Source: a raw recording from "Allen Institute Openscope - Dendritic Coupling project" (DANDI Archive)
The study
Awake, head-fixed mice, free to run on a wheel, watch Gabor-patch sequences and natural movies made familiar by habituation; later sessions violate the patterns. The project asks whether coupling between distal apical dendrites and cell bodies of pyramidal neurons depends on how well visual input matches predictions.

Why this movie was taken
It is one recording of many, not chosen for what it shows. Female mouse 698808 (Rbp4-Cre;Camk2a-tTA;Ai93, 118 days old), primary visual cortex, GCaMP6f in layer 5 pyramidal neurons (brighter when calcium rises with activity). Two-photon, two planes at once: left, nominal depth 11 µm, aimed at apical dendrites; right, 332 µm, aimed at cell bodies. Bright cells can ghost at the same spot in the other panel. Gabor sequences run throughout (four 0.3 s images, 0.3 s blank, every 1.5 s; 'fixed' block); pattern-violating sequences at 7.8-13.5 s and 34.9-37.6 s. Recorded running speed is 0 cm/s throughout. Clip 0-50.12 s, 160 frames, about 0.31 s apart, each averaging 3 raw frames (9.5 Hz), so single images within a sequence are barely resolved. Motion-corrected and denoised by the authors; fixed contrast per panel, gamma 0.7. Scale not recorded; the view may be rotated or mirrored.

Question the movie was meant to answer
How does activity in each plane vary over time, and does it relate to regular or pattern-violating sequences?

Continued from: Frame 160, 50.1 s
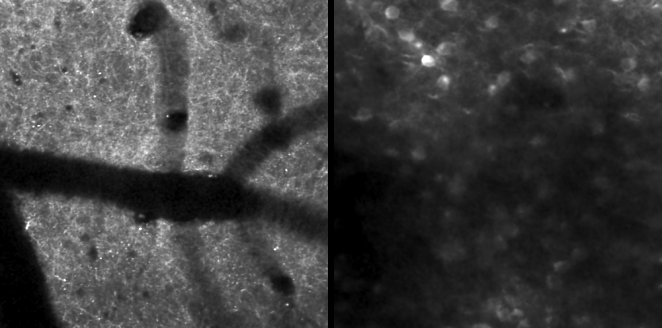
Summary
Layer 5 pyramidal neurons receive feedforward input largely near their cell bodies and feedback in apical tufts beneath the pia. GCaMP6f reports calcium in both places. With the mouse still, sparse, brief activity moves among cells.

In the tuft layer, separate branches light together and mostly clear within about 0.3 to 1 s. Multi-branch events occur near 4.1, 5.4, 8.2, 10.1, 14.5, 17.7 (the largest), 22.1, 24.6 and 49.2 s. Their synchrony suggests dendritic spikes or back-propagating bursts in one or a few tufts. Between about 25 and 48 s the tuft layer shows mainly small or scattered signals.

Deep somata fire one or a few at a time throughout, generally decaying more slowly than the dendrites. Some rise with tuft events, as at 4.1 and 24.6 s. Others burst without a broad one, as at 27.7 and 39.1 s.

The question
The movie answers partly. Activity in both planes is sparse, brief and staggered, and most frequent between about 10 and 18 s, when the background of both planes is also raised.

It is related to the sequences as such. Average calcium in both planes oscillates weakly, by about 1%, with the 1.5 s sequence period, and the first seven tuft events begin at nearly the same point in the cycle. One soma's pulses (2.5, 8.5, 10.1, 24.9, 29.6, 31.2 s) fall whole sequences apart. The dark vessel lumen hardly shares the rhythm, so stray screen light is unlikely, though leakage between planes could carry it from one to the other. A natural-movie clip from another mouse lacks the rhythm and one of the other Gabor clips shows it clearly, but the rest show it weakly or not at all.

No dependence on violation is established. Tuft events occur in the first violating block (8.2, 10.1 s) and during regular sequences (4.1, 5.4, 14.5, 17.7, 22.1, 24.6, 49.2 s), while the second block shows only local tuft signals (36.3 s). The rhythm persists through the first block; the second is too short to judge. A modest effect could be missed.

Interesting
1. One set of tuft branches fires at 5.4, 10.1 and 17.7 s, and each time the same deep, dendrite-like process rises and falls with it, about as fast. It is probably a trunk or proximal dendrite of the same cell. I am fairly confident of the pairing, since no shifted alignment matched as well, but no trunk is seen. A z-stack trace would test it.

2. The soma bright at 24.6 s with a tuft event also rises, at most half as high, at 10.7, 20.8 and 26.8 s without those branches. Perhaps only strong bursts reach the tuft: in slices, reliable distal signals needed somatic firing above 50 Hz (PMC6974354). With one coupled event this is a guess. Electrical recording from the soma during tuft imaging would test it.

3. Broad tuft events are rare from 25 to 48 s while somata keep firing. Arousal or inhibition of the tufts may have changed, or this is chance. In another clip from this mouse such events continue throughout, so a general run-down is unlikely. Longer recordings with pupil tracking would test it.

